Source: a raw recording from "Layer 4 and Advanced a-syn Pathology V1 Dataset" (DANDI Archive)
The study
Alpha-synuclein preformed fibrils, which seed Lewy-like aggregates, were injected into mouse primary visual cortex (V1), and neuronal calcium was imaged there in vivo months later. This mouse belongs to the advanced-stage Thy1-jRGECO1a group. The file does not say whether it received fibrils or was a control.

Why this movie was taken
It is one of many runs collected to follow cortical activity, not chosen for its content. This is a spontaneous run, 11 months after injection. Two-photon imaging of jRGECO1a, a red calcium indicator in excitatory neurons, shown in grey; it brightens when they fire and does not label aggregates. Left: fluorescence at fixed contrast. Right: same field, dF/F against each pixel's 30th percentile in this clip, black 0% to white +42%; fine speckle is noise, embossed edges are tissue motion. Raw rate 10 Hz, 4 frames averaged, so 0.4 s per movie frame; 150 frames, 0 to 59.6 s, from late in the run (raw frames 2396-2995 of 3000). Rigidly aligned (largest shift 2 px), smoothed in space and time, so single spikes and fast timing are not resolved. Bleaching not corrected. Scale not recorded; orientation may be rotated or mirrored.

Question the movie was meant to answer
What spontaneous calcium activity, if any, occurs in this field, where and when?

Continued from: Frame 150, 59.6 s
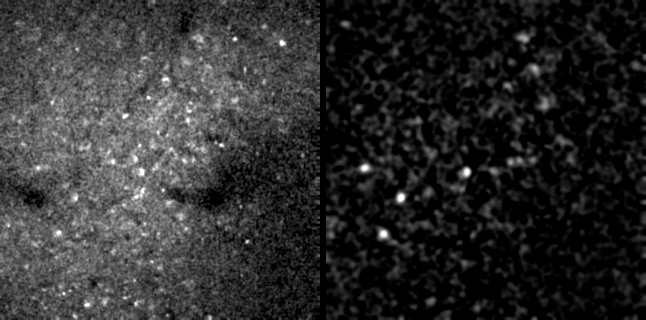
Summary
Excitatory neurons in mouse V1 fire without a stimulus, driven by recurrent, thalamic and arousal-related input. Spikes admit calcium, jRGECO1a brightens, and clearance dims it again. Here small, changing groups of neurons or processes brightened for about one to two seconds, and several sites fired repeatedly. A neuron below the dark, probably vascular, region had separate transients around 13-15 and 17 s. Groups rose near 27.6 and 38.4-38.8 s, with a lull at 40.0 s. A central neuron burst twice between 48.4 and 52.0 s, and two cells overlapped at 54.4-56.8 s, one starting about half a second earlier. The broadest recruitment, at least six sites at 22.4-22.8 s, was followed by a field-wide lull: fluorescence fell about 10% by 25 s and recovered by 27 s while fixed puncta kept their contrast, so neuropil activity probably dropped. The tissue left its focal plane at 18.4-22.8 s and from 56.8 s, so activity there is less certain. Four strong sites remained at 59.6 s, mostly in the lower left.

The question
The movie answers it well for most of the clip. Spontaneous activity clearly occurs: soma-sized transients match local brightening in the fluorescence, last several frames and then decay. The best examples lie in steady focus: below the dark region (12.8-17.6 s), central neurons (37.6-39.6, 43.2-45.2 and 48.4-52.0 s), and the lower-left ring-like cell and compact end of the elongated structure (54.4-56.4 s). Active sites are scattered across the field, without a travelling wave. Diffuse neuropil signal also rises and falls, with its deepest dip at 24-26 s. Co-activation during the two displaced periods is only partly resolved, although several sites of the 22.4 s group were still bright once focus had returned at 23.2 s. Spike timing, behaviour, causes and any effect of pathology cannot be determined.

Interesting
1. Some sites fire repeatedly at irregular intervals: a central one near 5.6, 16.0, 44 and 59 s, and one beside the upper vessel near 5.6, 30.4, 35.6 and 51 s. Two other neurons gave paired bursts about three seconds apart. I am confident of recurrence, but not of any rhythm. Longer, faster recordings with cell-attached electrophysiology could separate network drive from intrinsic bursting.

2. The field-wide lull at 24-26 s follows a period of tissue displacement, and a similar dip follows displacement in one other animal's run from this dataset. A movement bout that raises and then releases arousal-linked input could explain both. Confidence is moderate that the dip is not focus, low on its cause: blood-volume changes could also darken the tissue. Running and pupil records, with a calcium-insensitive reference label, would test it.

3. Many fixed bright puncta persist throughout, mostly without matching transients. Thy1-jRGECO1a mice are known to accumulate the indicator in lysosomes (PMC6181368; LAMP-1 co-localization in jRGECO1a-labelled V1, PMC4846379), so that is the likeliest identity, with age-related lipofuscin an alternative. Spectral imaging, LAMP1 and phospho-synuclein staining, and comparison with unlabelled and control mice could identify them.

